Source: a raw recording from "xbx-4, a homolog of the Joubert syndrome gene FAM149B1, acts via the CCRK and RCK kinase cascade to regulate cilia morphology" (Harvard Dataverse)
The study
The authors study XBX-4, the worm homolog of the Joubert syndrome protein FAM149B1, in sensory cilia. The collection holds live time-lapse movies of GFP-tagged XBX-4 in amphid, phasmid and AWA cilia, in wild type and dyf-18 mutants (DYF-18 is the worm CCRK kinase), with kymographs and particle velocity measurements.

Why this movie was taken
It is one of many recordings made to look for and measure particle movement. All deposited recordings are included, also those filed as not moving or discarded, so movement should not be assumed. It shows the head of a live dyf-18 mutant, imaged at the amphid cilia. Grey is GFP::XBX-4, expressed from the xbx-4 promoter (promoter and tag order inferred from the file name). Dendrites and tissue autofluorescence may also appear. Single plane, one channel (488 nm), 512 x 512 px, 0.133 µm per pixel; 308 frames, 0.301 s apart, 0 to 92.3 s. No stimulus is recorded; age, immobilisation and orientation are unknown. Light smoothing, fixed contrast, gamma 0.5 (brightest spots may clip), no bleach correction. The stack was probably motion-aligned, so shifting black edges and whole-image jumps or rotations can be artefacts.

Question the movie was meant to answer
Where is GFP::XBX-4 in these cilia without normal DYF-18, and do any GFP particles move along them?

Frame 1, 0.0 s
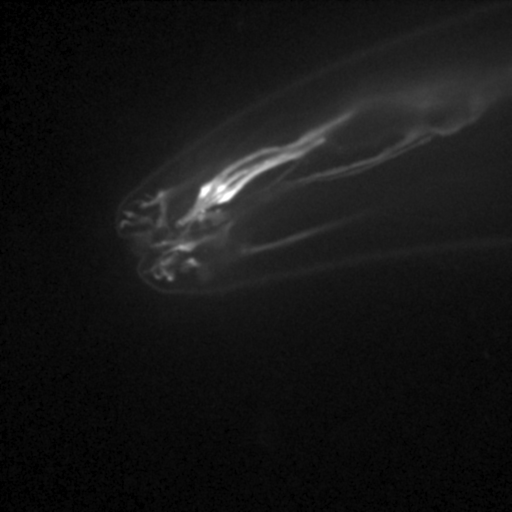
The system is the amphid, a paired head sense organ in which neurons send dendrites to the nose, each ending in one or two cilia. The cilia of most of its chemosensory neurons run together through a glia-lined channel to a pore. Intraflagellar transport (IFT) normally builds and maintains them: kinesin-2 motors, kinesin-II and OSM-3, carry trains from base to tip, and dynein-2 returns them. In other work, DYF-18 acts with the MAK-type kinase DYF-5 to regulate cilium length and IFT. This recording asks where XBX-4 settles without normal DYF-18, and whether it travels in particles.

In this mutant, GFP::XBX-4 fills the distal dendrites and is most concentrated in a few swellings where they end, probably the ciliary bases and periciliary compartments. Ahead of these, a dimmer bundle converges toward the nose for roughly 6–7 µm, probably the cilia, so XBX-4 seems to enter them but is more abundant behind them; thicker dendritic endings could add to that contrast. Without a wild-type comparison, the enrichment cannot be blamed on losing DYF-18. Fainter processes deeper in the head are probably other dendrites, while the irregular structures at the lips could be other sensory endings or autofluorescence. One frame cannot reveal transport.

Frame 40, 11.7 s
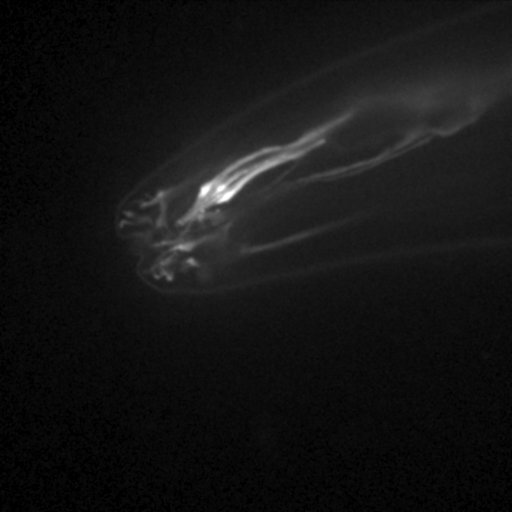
The dendrites and cilia hold GFP::XBX-4 in a nearly unchanged distribution over these 12 s. The same few swellings at the dendrite ends stay brightest, and the dimmer, presumably ciliary bundle ahead of them neither fills, empties nor changes length. The pool at the presumed ciliary base is therefore stable on this timescale, rather than a passing pulse of delivery. It could be XBX-4 anchored there, or a pool whose exchange with dendrite and cilium is balanced; steady brightness cannot separate the two.

No discrete particle can be followed along the bundle. In wild-type amphid cilia, IFT trains run at roughly 0.7 µm/s in middle segments and faster distally, so one could cross a bundle this long in about 10 s, moving only about 0.2 µm between exposures 0.3 s apart. A bright, isolated train should have been traceable, but overlapping cilia could hide faint ones, so transport is not excluded. The whole head dims by about a tenth, dendrites, bases and cilia alike, which points to bleaching rather than protein loss. In the last half second the outermost amphid dendrite instead brightens by about a fifth along much of its length at once, too fast and too uniform for XBX-4 arriving; the head has probably begun to move through focus.

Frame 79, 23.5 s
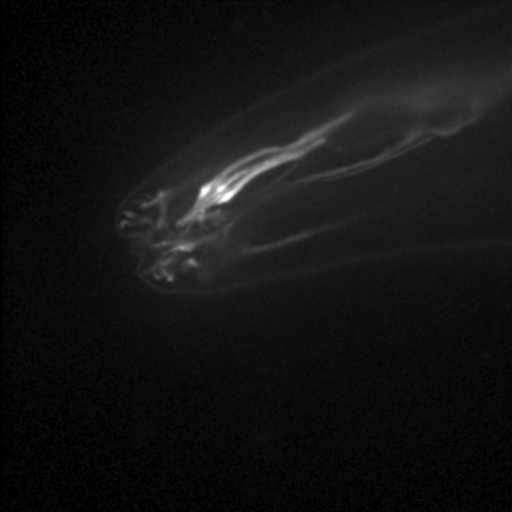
The head moves briefly and then settles, while GFP::XBX-4 keeps its distribution, so its enrichment at the dendrite ends has now outlasted at least two base-to-tip crossings at wild-type IFT speed. The outermost amphid dendrite brightens to about one and a half times its expected level, peaks near 16 s and is back by about 21 s, while its neighbour dims by about a tenth. From about 12.6 to 16–18 s the head is also turned by roughly 0.3°, with deeper dendrites and lips displaced by 0.1–0.2 µm relative to the bases. A small twitch or roll that carries one dendrite into the focal plane and another out explains this reversible change better than XBX-4 entering and leaving a dendrite.

The swellings stay brightest, the presumed ciliary bundle keeps its length and taper, and no particle can be followed. The dendrites are filled smoothly rather than dotted with separate carriers, which suggests that much of their XBX-4 is diffuse, or spread along membrane or microtubules. If the cilia hold a similar pool, a train carrying only a few XBX-4 molecules would barely stand out from it. The result therefore argues against large, bright, moving XBX-4 clusters, but not against sparse IFT cargo, and it cannot show whether losing DYF-18 altered transport.

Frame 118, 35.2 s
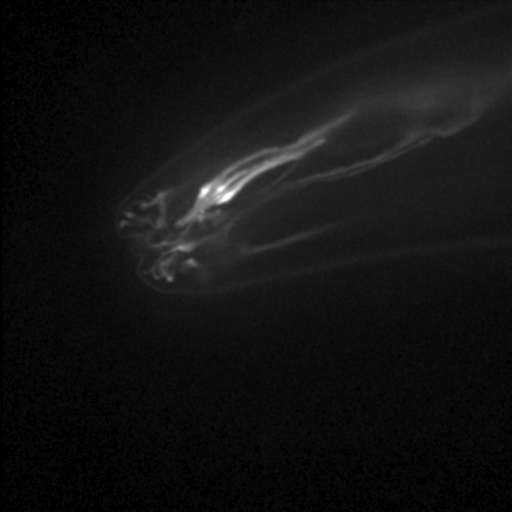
GFP::XBX-4 still holds the same distribution after 35 s: the swellings at the presumed ciliary bases remain brightest, the bundle ahead of them keeps its length and taper, and no particle can be followed along either cilia or dendrites. The amphid neurons therefore show no net redistribution of XBX-4 on this timescale.

The dendrites dim by nearly a fifth, about twice as much as the cilia and bases, and neither of those gains, so XBX-4 moving forward is an unlikely cause. Bleaching shared by the whole head explains part of the loss; the extra loss in the dendrites probably means that they are settling slightly out of focus. Meanwhile, a thin, curved process between the lips and the deeper dendrites becomes relatively clearer, which fits the same slow shift of head or focal plane rather than the process growing or filling with protein. Because the whole field is illuminated, the shared fading cannot show how fast XBX-4 exchanges at the base. Bleaching one swelling and watching it recover would test whether its pool is anchored or continually replaced.

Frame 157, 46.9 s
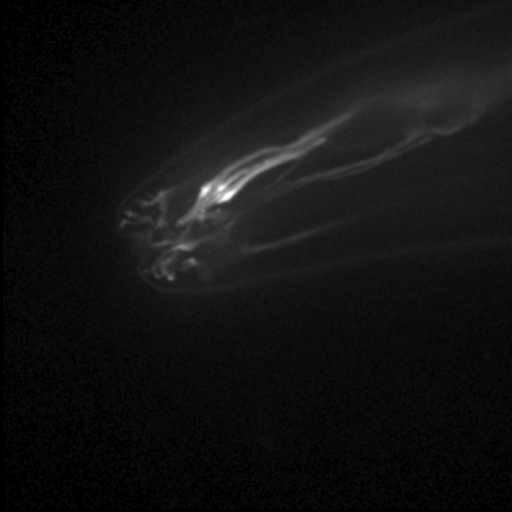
The amphid neurons still show no net redistribution of GFP::XBX-4 at 47 s: it remains richest in the swellings at the presumed ciliary bases, the bundle ahead of them ends at the same place, and no particle can be followed along cilia or dendrites.

Dendrites, bases, cilia and the thin, curved process behind the lips now fade almost in step, by less than a tenth over the interval. Such proportional fading fits bleaching, and gives no sign that XBX-4 leaves one compartment for another. At 35.5 s the whole head jumps by about 0.2 µm with all its parts together and without any brightness change, most likely an alignment step rather than a twitch. Focus is therefore fairly steady here, which makes this a better stretch for seeing transport than the earlier brief head movement, although faint cargo in overlapping cilia could still be missed.

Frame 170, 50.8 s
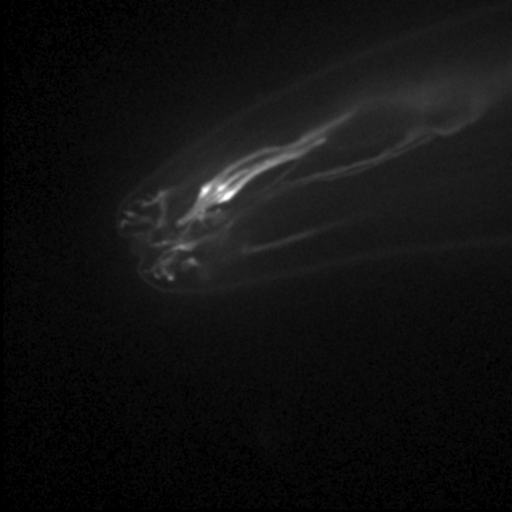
The amphid neurons hold GFP::XBX-4 in the same places over these 4 s: the presumed ciliary bases stay richest, the bundle ahead keeps its length and taper, and the finer endings at the lips keep their shape.

Because focus is steady, this interval is a fair test for transport. At about 0.7 µm/s, a typical wild-type middle-segment IFT speed, a train would advance about 0.2 µm between exposures and nearly 3 µm overall, less than half the bundle. A bright, isolated train, even one adding only about a tenth to the local ciliary signal, should therefore have been traceable, yet none can be followed. Fainter cargo could still be masked by the steady ciliary pool or by overlapping cilia, and trains may simply be infrequent, so 4 s without one does not show that XBX-4 is immobile or that losing DYF-18 stopped it.

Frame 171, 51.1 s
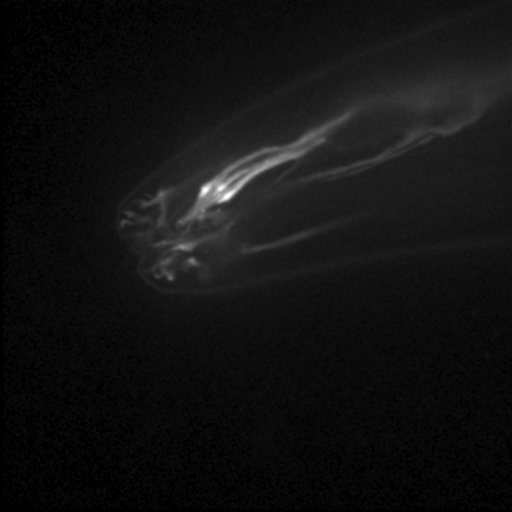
The head probably shifted slightly through the focal plane within this 0.3 s, while the amphid neurons kept GFP::XBX-4 in the same places. The amphid dendrites brighten by about a quarter along most of their length, and the faint dendrite on the opposite side of the head by about a fifth, just as the presumed cilia and the front of the curved process behind the lips dim by about a tenth, along with small spots at the lips and beside the cilia. These changes occur together in separate structures and span several micrometres, whereas an IFT train at 0.7 µm/s would advance only about 0.2 µm. Transport therefore cannot explain them, and simultaneous opposite changes fit a small twitch of the animal or a focus step, which cannot be told apart here.

The bases stay richest and the ciliary bundle keeps its length. The spot fading beside the bundle is a useful caution: a stationary pool of XBX-4 can seem to vanish between frames, so a particle should count as moving only if it can be followed stepwise along a cilium.

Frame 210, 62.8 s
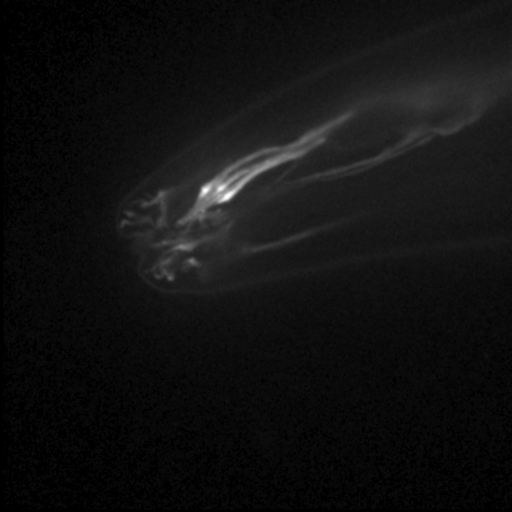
The amphid neurons show no visible redistribution of GFP::XBX-4 over these 12 s. Its richest pools remain in the swellings at the presumed ciliary bases, the bundle ahead keeps its length and taper, and no particle can be followed along cilia or dendrites at steps fine enough to trace a wild-type IFT train. The base pool has now persisted for about a minute.

The dendrites dim by more than a tenth and the swellings, especially the middle one, by somewhat less, while the bundle ahead barely changes. XBX-4 released from the bases into the cilia is an unlikely cause, because the bundle shows no matching gain and the dendrite on the opposite side of the head dims equally. Bleaching together with a slow return of the recent focus shift explains both the loss and its unevenness. Since this dimming is measurable, the swellings are not entirely clipped, so a large loss or gain of protein there should have been noticeable; balanced exchange would remain invisible.

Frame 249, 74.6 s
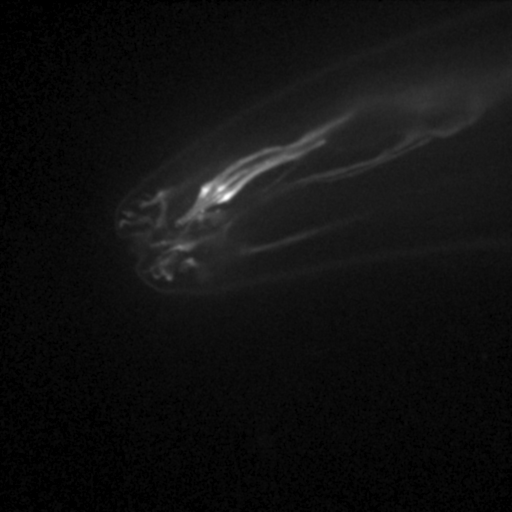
The head twitches again near the end of this interval, and the amphid neurons still show no net redistribution of GFP::XBX-4 after 75 s. The swellings at the presumed ciliary bases stay richest, the bundle ahead keeps its length and taper, and no particle can be followed along cilia or dendrites. The base pool is therefore stable for more than a minute, although balanced turnover would look the same.

From about 73 s the outermost dendrite brightens by about a quarter within a second or so while its neighbour dims, the head turns by about 0.3°, and the lips move about 0.1 µm away from the amphid bundle. The same dendrite brightened and the head turned by the same amount in the earlier movement near 12–16 s. This repeat fits the animal making the same small movement through focus, and argues further against XBX-4 surging into one dendrite. The blunt rear end of another dendrite shifts sideways by about 0.2 µm with the head but changes little in brightness; it is probably where that dendrite leaves the focal plane, since amphid dendrites continue back to cell bodies near the nerve ring.

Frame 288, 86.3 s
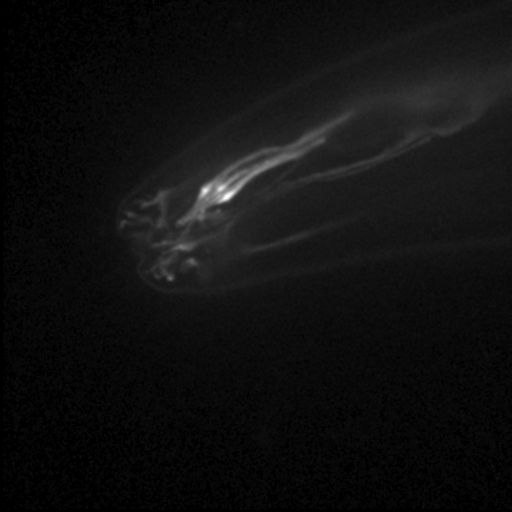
The amphid neurons keep GFP::XBX-4 in the same places through 86 s: the swellings at the presumed ciliary bases remain richest, the bundle ahead keeps its length and taper, and no particle can be followed along cilia or dendrites. The recording now spans about nine base-to-tip crossings at a typical wild-type IFT speed. A large delivery of XBX-4 into the cilia without matching return or loss should therefore have brightened them relative to their bases, and it has not. Either little enters over this time or entry and exit roughly balance; a small, slow accumulation could still be missed.

The head relaxes from its second movement. The outermost dendrite stays abnormally bright until about 78 s and then returns to its earlier trend by about 82 s, the head turns back near 79.5 s, and the lips move back toward the amphid bundle by about 0.1 µm. This reversal, like the first, shows that the dendrite was passing through focus rather than keeping newly arrived XBX-4. The blunt rear end of the neighbouring dendrite returns to its place, which further argues against a travelling cargo cluster.

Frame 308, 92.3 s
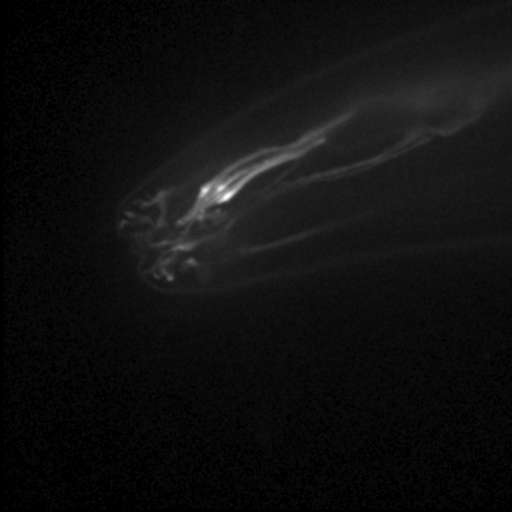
The amphid neurons end the recording with GFP::XBX-4 where it began: the swellings at the presumed ciliary bases stay richest, and the dimmer bundle ahead keeps its length and taper. Over these last 6 s, a train at 0.7 µm/s would advance about 0.2 µm between exposures and about 4 µm in all, yet no particle can be followed along cilia or dendrites. A faint dendrite on the opposite side of the head can be traced slightly farther back, more likely through a small focus change than through filling with XBX-4, since it does not brighten.

Without normal DYF-18, then, XBX-4 still reaches the dendrite ends and probably enters the cilia, with a base pool that persists for at least 92 s while bleaching removes nearly half of the signal everywhere. Along the bundle, tracks through the steady parts of the recording show no isolated train as bright as about a tenth of the local signal. Visible XBX-4 transport is not demonstrated here, although fainter cargo, or cargo hidden among overlapping cilia, remains possible. Kymographs along single cilia would be a more sensitive test, and matched wild-type recordings would be needed to attribute any of this to losing DYF-18.

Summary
Amphid neurons keep GFP::XBX-4 in a stable pattern throughout this 92 s recording from a dyf-18 mutant. These neurons send dendrites to the nose, where their cilia sense the environment; IFT motors normally build and maintain those cilia. At 0.0 s XBX-4 fills the distal dendrites smoothly, is richest in a few swellings where they end (probably ciliary bases and periciliary compartments), and is dimmer in the tapering bundle ahead, probably the cilia.

The whole head loses nearly half of its signal by 92.3 s, at a similar pace in dendrites, bases and cilia, which fits bleaching rather than transfer. The main events are small movements of the head through focus. In two similar, reversible episodes, about 11–21 s and 73–82 s, the head turns by roughly 0.3° and the outermost dendrite brightens by up to a half and about a third, respectively, while its neighbour dims. At 51.1 s, within one exposure, dendrites brighten by about a quarter as the cilia dim by about a tenth. None of these changes travels along a process. At 92.3 s the bases remain richest and the bundle keeps its length. The base pool is thus maintained, by anchoring or by balanced exchange, and steady brightness cannot separate these.

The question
The movie answers partly. Without normal DYF-18, XBX-4 occupies dendrites, is enriched at presumed ciliary bases and probably enters the cilia, as the 0.0, 50.8 and 92.3 s frames show. Another dyf-18 animal from the collection shows similarly filled dendrites, bright endings and a dimmer bundle ahead. No ciliary or transition-zone marker confirms those compartments.

No GFP particle could be followed along the ciliary bundle or dendrites at any time, although exposures 0.3 s apart would show a wild-type IFT train moving in steps of about 0.2 µm. Outside the focus shifts, an isolated train adding about a tenth of the local signal, at a typical IFT speed, should have been seen along the lines followed. Fainter cargo, or cargo hidden among overlapping cilia, remains possible, so this is not evidence of immobility. Two wild-type recordings also show bright, tapering structures behind the nose, but they differ in orientation, focus and display contrast. Neither the enrichment nor the lack of visible particles can therefore be attributed to losing DYF-18.

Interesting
1. The dendrite-end swellings differ in brightness: the one farthest from the nose tip of the bundle ends clearly brighter than its neighbours, although all are clipped at the start, so their early ranking is unknown. Neurons may hold different amounts of XBX-4, but overlap and focus could contribute. Confidence is low to moderate; cell-specific markers, z-stacks and unclipped exposures would test it.

2. XBX-4 extends smoothly through the distal dendrites, far behind the presumed bases. It could be a soluble reserve, bind membrane or microtubules, or reflect overexpression. The distribution is clear, its cause is not. Endogenous tagging and dendritic photobleaching, with free GFP as a comparison, would help.

3. Irregular, branched structures at the lips also give signal, and keep their general shape throughout. XBX-4 may occupy other sensory endings, such as labial cilia, or these may be cuticle autofluorescence. Confidence in neuronal identity is low. Untagged controls and ciliary markers would distinguish these; if neuronal, comparing wild type would show whether DYF-18 affects their shape.

